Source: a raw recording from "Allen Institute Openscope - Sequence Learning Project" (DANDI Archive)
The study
Head-fixed mice on a running wheel passively watch three 2 s greyscale natural movie clips (A, B, C) while two-photon microscopy images four visual cortical areas at two depths each. Random-order sessions come before and after training on a fixed A-B-C sequence. The study asks whether cortical neurons come to predict a learned sequence, and whether this is common to several areas.

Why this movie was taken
It is one of many recordings, not chosen for its content; a random-order session after three training sessions, 43 min in. Awake male mouse 684475, 108 days old, Cux2-CreERT2;Camk2a-tTA;Ai93; primary visual cortex, 265 µm deep. GCaMP6f in upper-layer excitatory neurons brightens when a cell fires. Left: fluorescence, fixed contrast. Right: same field, dF/F against each pixel's median in the clip, 0 to +47%; flickering speckle is noise. Pixels 1.2 µm; 142 frames, about 0.42 s apart, each averaging 4 raw frames, so fast events are blurred; motion-corrected, smoothed. Onsets (s), 2 s each: A 4.8, 18.8, 26.8, 30.8, 46.8, 52.8, 56.8; B 0.8, 12.8, 22.8, 32.8, 38.8, 44.8, 58.8; C 2.8, 8.8, 10.8, 16.8, 20.8, 28.8, 50.8, 54.8; grey -1.2, 6.8, 14.8, 24.8, 34.8, 36.8, 40.8, 42.8, 48.8. Recorded running speed: 0 cm/s.

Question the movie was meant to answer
Which cells, if any, change brightness, when, and is there any relation to the clips or grey screen?

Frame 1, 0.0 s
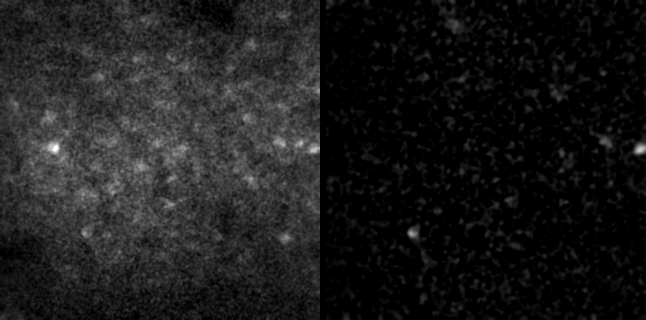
These are upper-layer excitatory neurons of primary visual cortex in an awake, stationary mouse, most likely layer 2/3 pyramidal cells at this depth. They receive visual drive relayed through layer 4, along with recurrent and feedback input from higher areas. When a cell spikes, calcium enters through voltage-gated channels and binds GCaMP6f, which brightens quickly and fades over several hundred milliseconds. In other work, layer 2/3 firing is sparse, each cell being driven by particular features, so a clip should recruit few cells. After three sessions of A-B-C training, the random order here can help separate responses to clip content from signals tied to what preceded it.

The screen has been grey for about 1.2 s, and most of the population is quiet. Two compact, soma-sized spots stand clearly above their own medians, one cell in the lower left of the field and one at the right edge, with a weaker rise in a neighbour near that edge. These cells have probably fired recently, either spontaneously or in response to the switch to grey, or carry calcium left over from the previous clip; one frame cannot decide. The brightest cell, on the left, shows no dF/F rise, so its brightness is probably high resting fluorescence or sustained activity, rather than a new transient.

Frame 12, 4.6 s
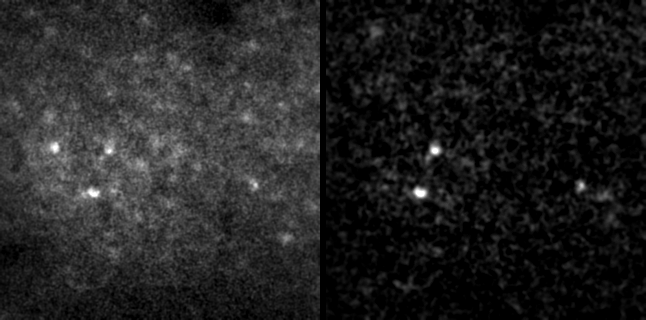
During B and then C, small groups of neurons fire in turn while most of the population stays quiet. The lower-left cell brightens further by 0.8 s, so leftover calcium alone no longer explains it; it was probably still firing late in the grey period. It dips, then brightens again at 1.7 to 2.1 s, which needs new spikes during B, and has faded by 2.5 s, as has the right-edge cell. From about 0.9 s into B a faint diffuse signal rises across the field, probably from visually driven axons and dendrites, and at 2.1 s a cell right beside the steadily bright left cell also brightens.

Around C's onset, two upper cells brighten modestly, too close to the switch to separate a late B response from an early C response. A lower-right cell is strong about 1 s into C and already fading at 4.6 s, when two left-side cells are bright. This staggered order would fit cells driven by different moments of C, but spontaneous firing remains possible after one presentation. C follows B here, as in training, so content and expectation cannot be separated. The steadily bright left cell barely changes, supporting a high baseline.

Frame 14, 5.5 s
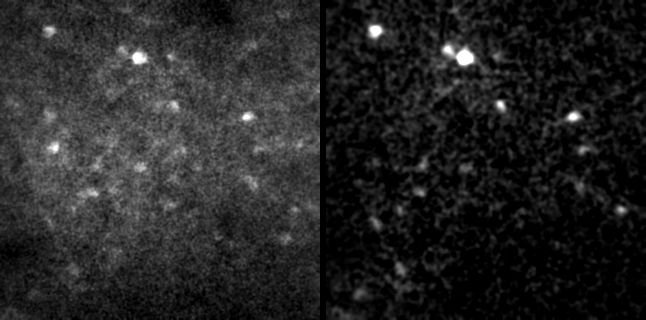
A different, larger group of neurons is recruited as C gives way to A, while the late-C cells fall silent. By 5.0 s, about 0.2 s after A's onset, an adjacent upper pair, a central cell and a right-hand cell have begun to rise, and all are stronger at 5.5 s, when weaker signals also appear elsewhere. This near-synchronous rise fits visual drive from A's first images, or from the abrupt change of scene, better than independent spontaneous firing. The upper-left cell is less clear: it was faintly raised at 4.6 s, so its firing may have begun late in C.

Of the two late-C cells, the upper has faded by 5.0 s, whereas the lower stays bright then and drops by 5.5 s, probably because it fired longer before GCaMP6f lost its calcium. Repeats of A after other clips or grey will show whether this group follows A's content, the transition or the preceding C.

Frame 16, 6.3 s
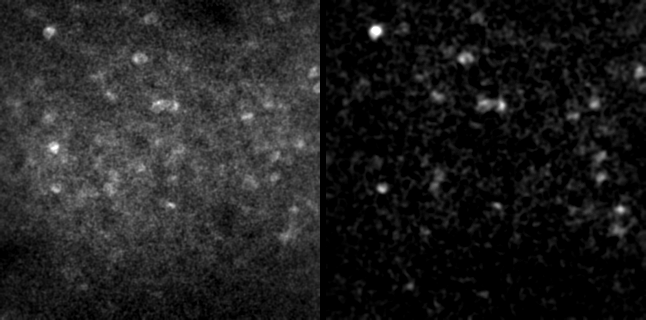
Activity passes from the cells recruited near A's onset to other neurons while A continues, so the response is not just one burst at the scene change. The adjacent upper pair and the right-hand cell fade from 5.5 to 6.3 s, consistent with firing that has slowed or stopped while calcium is cleared and unbinds from GCaMP6f. The larger of the pair now shows a dim ring, as expected when the sensor fills the cytoplasm but is largely excluded from the nucleus.

About 1.1 s into A, a lower-central cell brightens briefly, and two right-side cells also rise. By 6.3 s, a left-side cell and one at the upper right edge have joined. The central cell dips and partly recovers beside a newly active neighbour, perhaps through renewed firing. The upper-left cell stays strong throughout, so it probably keeps firing. Changing movie features could drive this turnover, but one presentation cannot exclude spontaneous activity.

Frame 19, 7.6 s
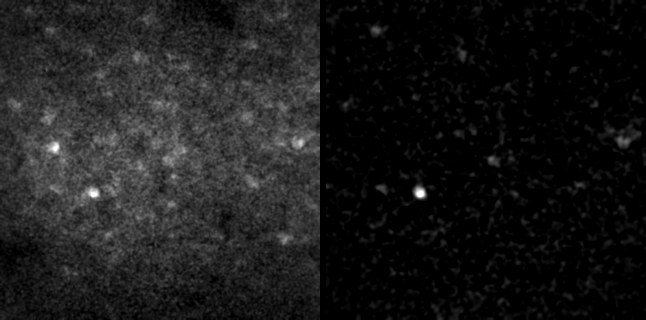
Most of the population falls quiet as A ends and the screen turns grey, leaving one neuron strongly active. The central pair and the upper cell have lost most of their signal by 6.7 s, so their firing probably slowed before grey could have silenced them. The upper-left and left-side cells fade more gradually through 7.6 s, as calcium clears and firing stops. The background also dims by 7.6 s, perhaps because less activity reaches the surrounding axons and dendrites once visual drive is removed.

The lower of the two late-C cells, a lower-left neuron that had fallen silent during A, fires again at 6.7 s, peaks near 7.1 s and is only slightly weaker at 7.6 s. Its rise straddles the switch, so averaging leaves late-A drive, an offset response and spontaneous firing all possible; continued brightness under grey need not mean continued spiking. Having fired late in C as well, it does not simply respond to the loss of the movie. A weaker central cell rises at 7.1 s and a right-side cell by 7.6 s, later and better candidates for offset or spontaneous activity. Other A-to-grey switches can test this.

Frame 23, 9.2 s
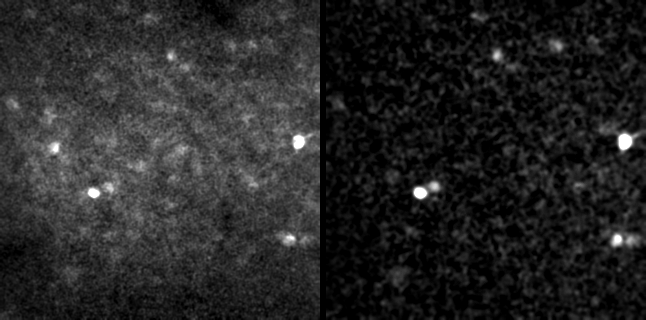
C's onset recruits a new group of neurons within about 0.4 s, after a grey period in which only a few cells fired. Under grey, the lower-left neuron stays intense from 8.0 to 8.8 s. It must therefore have kept spiking well after A ended, which leftover calcium from late A cannot explain. A weaker cell to its left rises and fades, and a lower-right corner cell is active by 8.4 s, too early to be driven by C.

At 9.2 s a right-edge cell flares along with a short process, probably a dendrite. The corner cell's neighbour, a cell beside the lower-left neuron and two upper cells also rise. Diffuse signal lifts across the field, probably from visually driven axons and dendrites. This synchrony fits visual drive, from either C's first images or the end of grey. Of these cells, one upper cell and the corner cell's neighbour were also raised, more weakly, around C's first onset, and their return without B before it favours a C response over a late-B one. The right-edge cell lies apart from the edge cell active at 0.0 s.

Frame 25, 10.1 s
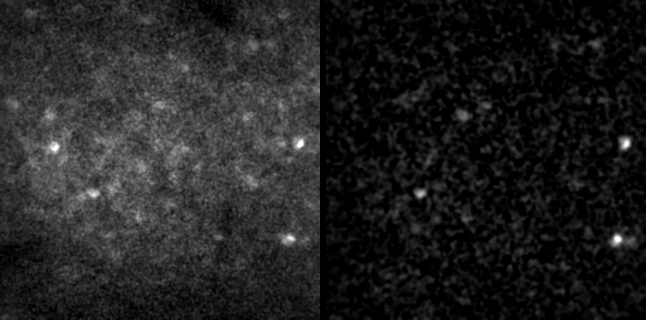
The C-onset response proves brief for most of its cells, and few new neurons are recruited over the next second of the clip. The two upper cells and the cell beside the lower-left neuron have largely faded by 9.7 s, and the diffuse signal has dropped too, as expected if a short burst of spikes at the scene change soon gave way to adaptation, inhibition or less effective images.

The right-edge cell fades more slowly, its process disappearing before its soma, probably because thin dendrites clear calcium faster. The earlier notes report no strong flare from this cell at C's first onset, so it may depend on the grey-to-movie change, or simply vary between trials.

The corner pair stays active longer: the right-hand neighbour strengthens at 9.7 s, then drops by 10.1 s while its partner remains bright. The lower-left neuron, active since grey, finally decays, probably as its firing slows. A faint upper-central cell at 10.1 s is only a tentative new response.

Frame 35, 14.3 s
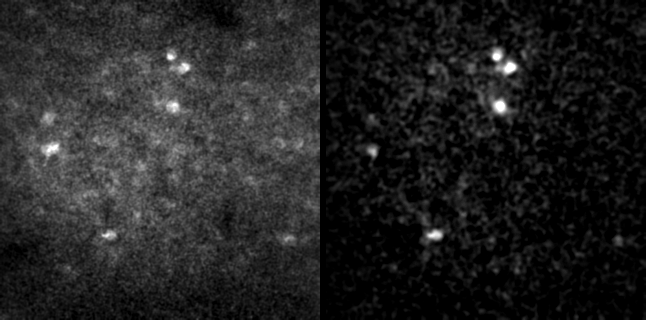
The second C recruits far less onset activity than the first, and B drives little until a strong group fires late in the clip. The right-edge cell keeps fading at 10.9 s and does not flare again at 11.3 s, so its earlier flare probably needed the grey-to-movie change, or this response has adapted. The upper C-onset cell and the corner cell's neighbour rise only a little at 11.3 s. A left-central cell fires near the end of both Cs, at 10.5 and 12.6 s, a candidate for drive by a late C image. Without a strong burst at C-to-C or C-to-B, there is no sign of a broad surprise signal when the trained order is broken. The lower-left neuron brightens again by 10.9 s, too near the switch to assign to either C, then weakens.

By 14.3 s, about 1.5 s into B, an adjacent upper pair, a cell below them and a bottom-left cell are all bright, and the neighbour of the steadily bright left cell is raised. The cell below leads, at 13.9 s; all were quiet or faint at 13.4 s. Diffuse signal peaks with them. The same neighbour and the diffuse signal also rose about 1.3 s into the first B, which favours a particular B image, although the other cells did not fire then. One of the upper pair is the C-onset cell, so it is not B-selective.

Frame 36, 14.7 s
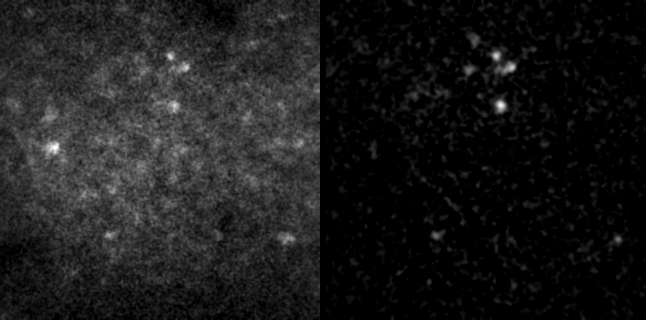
The late-B group is already falling quiet at the end of the clip, as expected if its cells fired a short burst together and then slowed or stopped while calcium cleared from GCaMP6f. The bottom-left cell loses most of its signal within 0.4 s, and the neighbour of the steadily bright left cell nearly all of it. The adjacent upper pair dims less completely, and the cell below them stays strongest, so it probably fired more spikes or for longer. The diffuse signal collapses too, as it did at the end of the first B.

The fall begins around the switch to grey, and averaging may let this frame include some of it. Loss of visual drive is unlikely to be the whole cause, because so large a drop needs firing to have slowed before or right at the switch, and the first B's diffuse signal fell although another clip followed. A brief B image would explain both the shared rise and the shared fall; a spontaneous burst could too, but would not be expected to recur at this time. Two faint rises beside the upper pair are only tentative.

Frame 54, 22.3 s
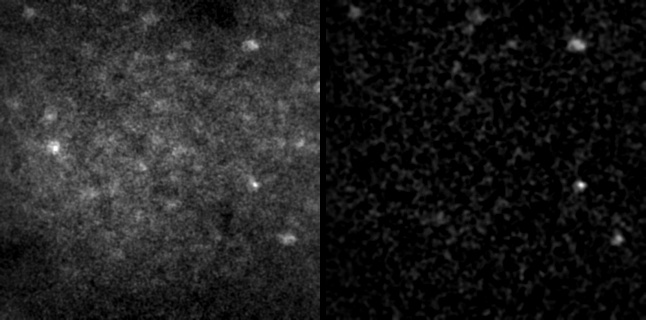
Strong firing occurs under grey, so the largest transients here do not need a clip. By 15.1 s, 0.3 s after B ended, the lower-left neuron and a corner cell are intense. By 15.6 s the neighbour of the steadily bright left cell and the cell that was active at 0.0 s have joined, and at 16.0 s the late-B cell below the upper pair fires anew. This could be an offset response or a spontaneous episode. The neighbour is quiet by 17.2 s; the lower-left neuron stays intense into C, then fades by 18.5 s.

This C recruits neither the right-edge cell nor the usual upper onset cell, though a top cell, already active before the switch, and the other member of the late-B pair are raised. A different lower cell is strong late in C. About 0.5 s into A, the upper C-onset cell and two cells at the upper right rise briefly.

The next C recruits familiar cells: at 21.0 s the upper onset cell and the corner cell's neighbour, as around 2.9 and 9.2 s, then by 21.4 s the top cell and the lower-right cell that fired early in the first C. An upper-right cell appears by 22.3 s. C therefore drives a partly repeatable set, though not on every presentation.

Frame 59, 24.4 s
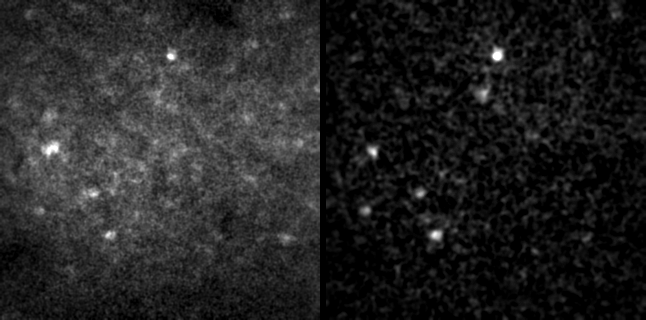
Late in B, a scattered group of neurons fires together again, strengthening the case that an image in this clip drives them. By 24.4 s, about 1.6 s into B, an upper cell is intense and a weaker cell below it, a bottom-left cell and another left-side cell are raised. The neighbour of the steadily bright cell, up since 24.0 s, remains active. The upper cell, the bottom-left cell and the neighbour are the same cells as at 14.3 s; the cell below is a different one, and the other upper-pair member is silent. The diffuse signal peaks again as well. Both full groups followed C. The first B, after grey, shared only the neighbour and the diffuse rise, so a context effect is possible for the group but not needed for those two.

The late-C cells weaken by 22.7 s, before B begins, so the switch did not start their decline. The left-central cell that fired late in two earlier Cs flares then and is nearly gone by 23.1 s, which supports a late-C image driving it. The lower-left neuron peaks at 23.5 to 24.0 s, then fades during B; since it is the grey-active cell, its proposed grey preference is weakened.

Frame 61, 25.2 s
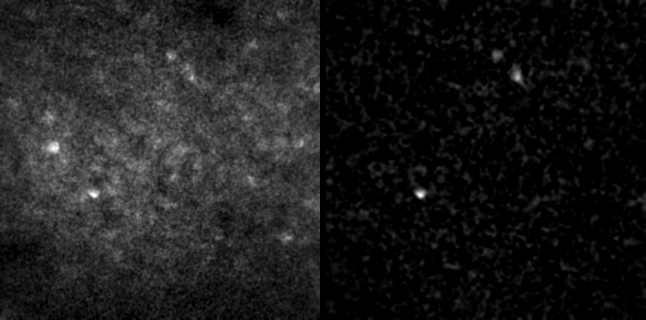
The late-B group falls quiet as the clip gives way to grey, and two other responses emerge within about 0.4 s of the switch. By 24.8 s the cell below the upper one, the two left-side cells and the bottom-left cell have lost nearly all their signal, repeating the collapse after the previous B. This fits a brief B image driving them, with firing slowing before grey could account for the drop. The intense upper cell holds through 24.8 s and is mostly faded by 25.2 s, so it probably fired more or longer.

The lower-left neuron, weak at 24.8 s, brightens again by 25.2 s, which requires new spikes under grey. It also became active within about 0.4 s of the two earlier movie-to-grey switches, so this revives the idea that losing the movie excites it, though it fires during clips just as strongly. An upper cell rises with a tapering extension, probably a proximal dendrite; one event cannot separate an offset response from spontaneous firing.

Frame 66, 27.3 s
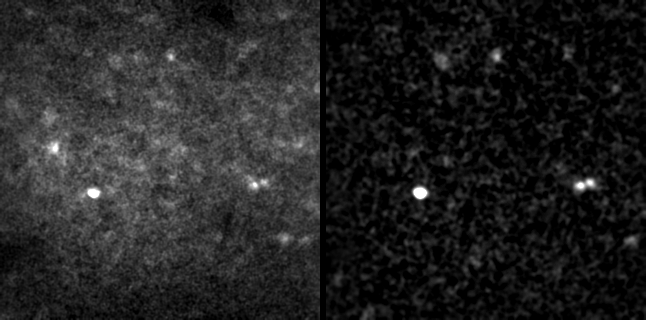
The strongest firing comes well into this grey period rather than at the switch. The two cells that rose just after B ended are almost silent by 25.6 s, so each probably fired a short burst that GCaMP6f quickly stopped reporting. The right-side cell then fires by 26.1 s, with faint signal beside it that is either dendrite or neighbouring cells. By 26.5 s the lower-left neuron is intense, so it must have fired anew about 1.5 s after the movie vanished. In the two earlier grey periods the same neuron began firing near the switch and stayed active, so its timing under grey is variable, and high spontaneous activity explains it at least as well as a fixed delayed response.

A's onset at 26.8 s does not silence it. By 27.3 s the right-side cell fades while its immediate neighbour brightens, and two upper cells rise modestly as diffuse signal lifts across the field. One of the two is the upper cell seen at C onsets; it was also up about 0.5 s into both earlier As, so it may respond to the start of several clips. The strong upper pair of the first A does not return. The lower-right corner cell appears at 26.9 s, too near the switch to assign.

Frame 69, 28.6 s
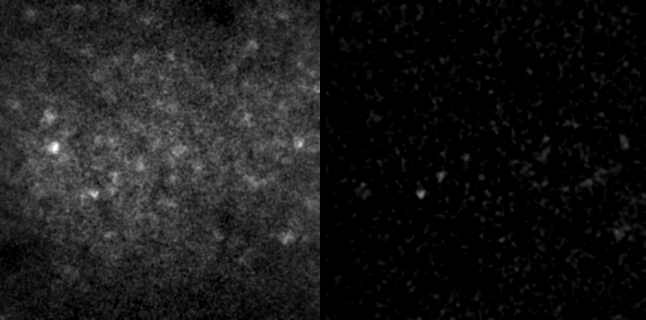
Clip A fails to recruit a strong second wave, and the cells active around its onset fall quiet while the clip is still playing. The right-side pair is already weak by 27.7 s. Of the two upper cells, the left one has gone by then and the other by 28.2 s, so any A-onset response was small and brief. The lower-left neuron lasts longest, still intense at 27.7 s and weak by 28.6 s, consistent with spiking that slowed during A while GCaMP6f lost its calcium. It has faded in this way during several clips, so movie drive may suppress it, though a burst simply ending would look the same.

A faint neighbour of that neuron, from 28.2 s, and a weak upper-right cell at 27.3 to 27.7 s are the main additions; the upper-right cell also rose early in the A at 18.8 s. The first A had strong turnover at this stage, but the A at 18.8 s, which also followed C, recruited only a few cells. Trial-to-trial variability therefore explains the difference better than the preceding clip. The diffuse signal, raised at onset, falls below its median by 28.6 s. It also declined through the earlier As, and the tissue stays in register, so waning drive from A's later images is more likely than a focal shift.

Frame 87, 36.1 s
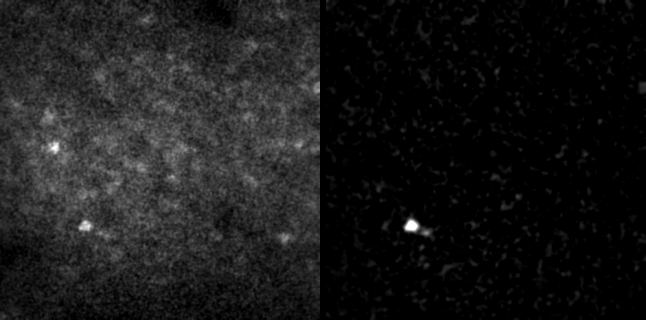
Different small groups of neurons fire in turn, and several earlier links are tested. Soon after C's onset the upper onset cell, the lower-right cell seen at earlier C onsets and, by 29.4 s, the top cell are raised, repeating part of the C response. By 29.8 s the lower-left neuron has fired anew and is intense, so movie drive does not simply suppress it. The lower-right cell is raised again during B, so it prefers C without being specific to it.

A's onset recruits little. By 32.4 s, 1.6 s into A, two neighbours at the upper right edge are intense. One of them joined at a similar time in the first A, so late-A drive is plausible; it falls silent, then fires anew from 33.6 s, during B.

The diffuse signal rises again about 0.8 to 1.2 s into B, and the neighbour of the steadily bright cell fires at 34.0 s, as in all three earlier Bs. The upper and bottom-left members stay silent throughout. This B followed A, the trained order. As it ends, the steadily bright left cell shows a clear rise of its own.

Under grey, the second upper-right edge cell is intense at 35.3 s, and at 36.1 s the cell first seen at 0.0 s, below the usual lower-left one, fires strongly beside a weaker dendrite or neighbour. Grey firing is therefore not one cell's property.

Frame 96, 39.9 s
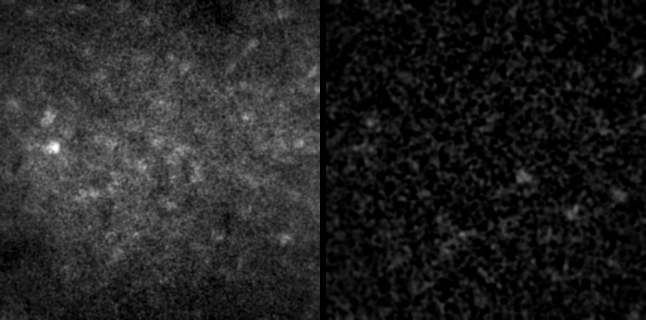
The population falls almost silent during the longest grey period so far, so grey itself does not sustain firing. The lower cell active at 36.1 s is weak by 37.0 s and undetectable by 37.4 s, as expected once spiking stops and GCaMP6f loses its calcium; no comparable transient follows for almost a second, and the diffuse signal stays low. This weakens the idea of a regular mid-to-late grey response and favours sporadic bursts.

From 38.2 s a right-side cell and the steadily bright left cell brighten, joined at 38.7 s by a cell just above and beside the bright one; all have faded by 39.5 s. The rise begins about 0.6 s before B, so visual drive cannot have started it, and brief spontaneous co-firing is more probable.

Early B after grey recruits only faint cells. By 39.9 s, 1.1 s into the clip, dF/F nevertheless rises across the field, at the same point as in every B so far, so visually driven neuropil is the best explanation. In other work, neuropil in this layer responded to gratings more reliably than the cell bodies beside it (PMC5519560). A straight dendrite-like process also appears, so a slight change of plane could add to it.

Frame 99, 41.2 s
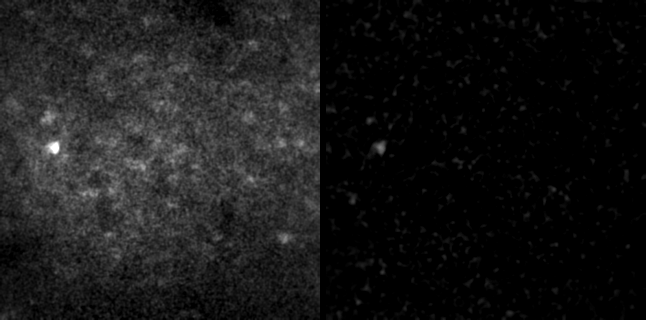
Only part of the late-B ensemble reassembles. At 40.3 s, about 1.5 s into B, the bottom-left member fires again, as at 14.3 and 24.4 s, while an upper-central cell and the already faint central cell are weakly raised. None of the earlier upper cells is evident, and the bright cell's neighbour is at most faint. The bottom-left cell has now fired at the same point in B twice after C and once after grey, so a B image probably drives it and C beforehand is not required. The full group has followed only C-to-B; that allows a context effect, but trial-to-trial variability is as likely with so few repeats.

The steadily bright left cell then flares at 40.8 s and has mostly faded by 41.2 s, suggesting a short burst around the switch to grey. It also rose near the end of the previous B, so late-B or offset drive is possible, although its rise at 38.2 to 38.7 s shows it can fire spontaneously too.

Field-wide signal is high through 40.3 s and falls by 41.2 s, as at the end of earlier Bs, consistent with neuropil losing its visual drive. The straight process fades as well, so a slight change of plane may contribute.

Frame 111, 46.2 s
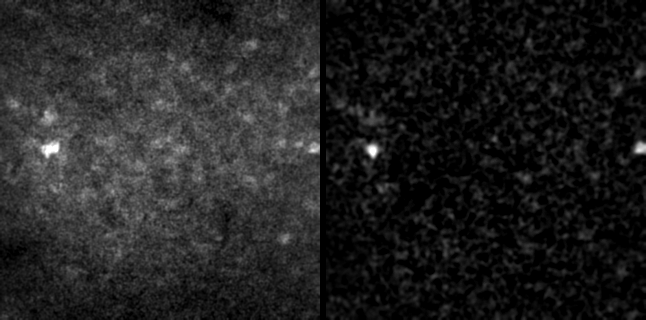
Long stretches of near silence separate brief, mostly single-cell bursts, and the strongest late-B response is now one neuron rather than an ensemble. Under grey, a left-central cell fires at 41.6 s, a cell near the lower border is intense at 42.0 s, and a right-edge cell peaks at 42.4 s. By 42.9 s the lower cell has nearly faded and a different left-side cell fires, itself almost undetectable by 43.7 s. This turnover fits sporadic spontaneous spiking better than a shared response to losing the movie.

B starts at 44.8 s, yet little is active 0.6 s in. From 45.8 s the diffuse signal rises, as in every earlier B, and an upper-right edge cell, a right-hand cell and, weakly, one member of the 14.3 s upper pair brighten. At 46.2 s, 1.4 s into B, the immediate neighbour of the steadily bright left cell is intense. It has now fired late in five of six Bs, after C, A or grey, so a B image very probably drives it; its grey burst at 16.0 s shows that it is not exclusive to B. The bottom-left member stays quiet.

The right-edge cell fires again too. It is the edge cell active at 0.0 s, not the one that flared at C's onset at 9.2 s, so it says nothing about that response.

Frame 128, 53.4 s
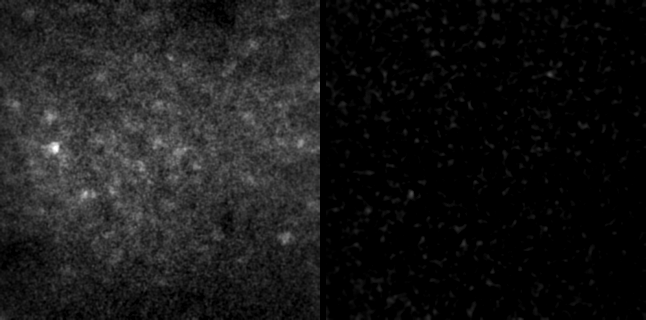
Familiar clip responses largely fail to appear, and firing stays with a few cells at a time. The steadily bright left cell flares at 46.7 s as B ends, the third B in a row at whose end it brightens. It dims at 47.5 s, then is intense again from 47.9 to 48.8 s, so it has fired anew during A and does not need B. By 49.6 s, under grey, it is weak, so its firing had probably slowed. A central cell fires at 48.3 s, 1.5 s into A.

A lower-border cell rises late in A, is intense under grey at 50.0 s, weakens as C begins, then strengthens by 51.7 s, which requires new spikes. Its activity spans all three conditions, arguing against a purely C-driven or grey-driven response. An upper-right cell is intense from 50.0 s, well before C at 50.8 s, so it was firing under grey.

C itself brings back neither the upper onset cell nor, beyond a faint rise, the lower-right cell that marked most earlier Cs; the central cell fires about 0.5 s in instead. At 53.4 s, 0.6 s into A, almost every cell is silent and the diffuse signal is low. The first A's onset group was strong at this point, so that burst was not a reliable response to A; reduced excitability or a different brain state could account for both failures.

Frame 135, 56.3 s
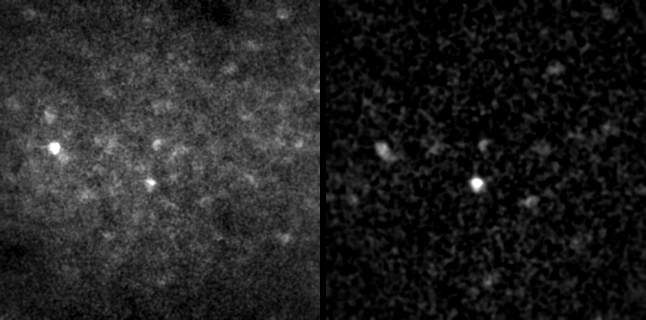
Clip A does recruit neurons, but about 1.4 s in rather than at its onset. By 54.2 s a central cell, a neighbour just below it and weaker cells toward the lower border have risen together from near silence. By 54.6 s, still before C starts, they have largely faded, so they probably fired a short shared burst that ended without a clip change. The central cell also fired about 1.5 s into the previous A, at 48.3 s, so a late-A image may drive it, although it was silent in the first four As. These are not the central and lower-central cells active at this stage of the first A.

The central cell is active again by 55.1 s and intense at 55.5 s, 0.7 s into C. This requires new spikes and shows that it is not selective for A; it also fired about 0.5 s into the previous C. As it fades, a different cell below it strengthens from 55.9 to 56.3 s, while a right-side cell rises only briefly. The steadily bright left cell and a cell just below and to its right are also raised by 56.3 s, during C; the late-B neighbour, on the other side, is not. Changing images or sporadic firing could produce this turnover.

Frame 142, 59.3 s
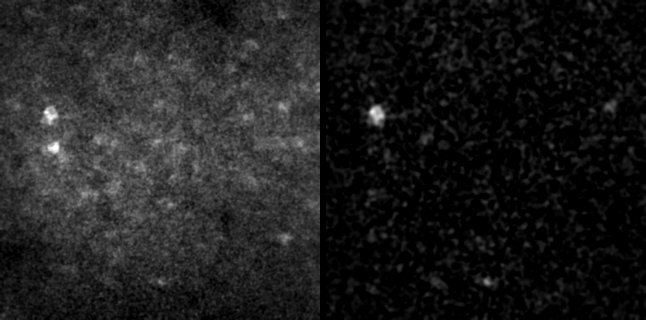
Clip A again recruits scattered neurons, from 0.8 s in, but they peak in sequence and are mostly not those of the previous A. The cell below the central one, intense late in C, is dimmer by 56.7 s and fades gradually through A's first half second. At 57.6 s the cell just above the steadily bright left cell and the bright cell's late-B neighbour are strong together, so the neighbour prefers late B without being exclusive to it. By 58.0 s an upper-right cell, already active late in C, and a left-central cell have risen; the central cell is only weakly raised. At 58.4 s a second upper-right cell and another left-central cell peak. The diffuse signal is raised through A's first 1.2 s and then falls. The changing membership argues against a fixed A ensemble.

Across the switch to B, the second left-central cell stays bright and then nearly vanishes by 59.3 s. The cell above the steadily bright one, which had dimmed, is then strong again with a faint process, probably a dendrite, so it fired anew. A-to-B, the trained transition, brings no broad response in the 0.5 s shown. Overall, most single-cell firing is sparse and variable, while the diffuse signal and a minority of cells follow the clips; too few repeats are available to show prediction.

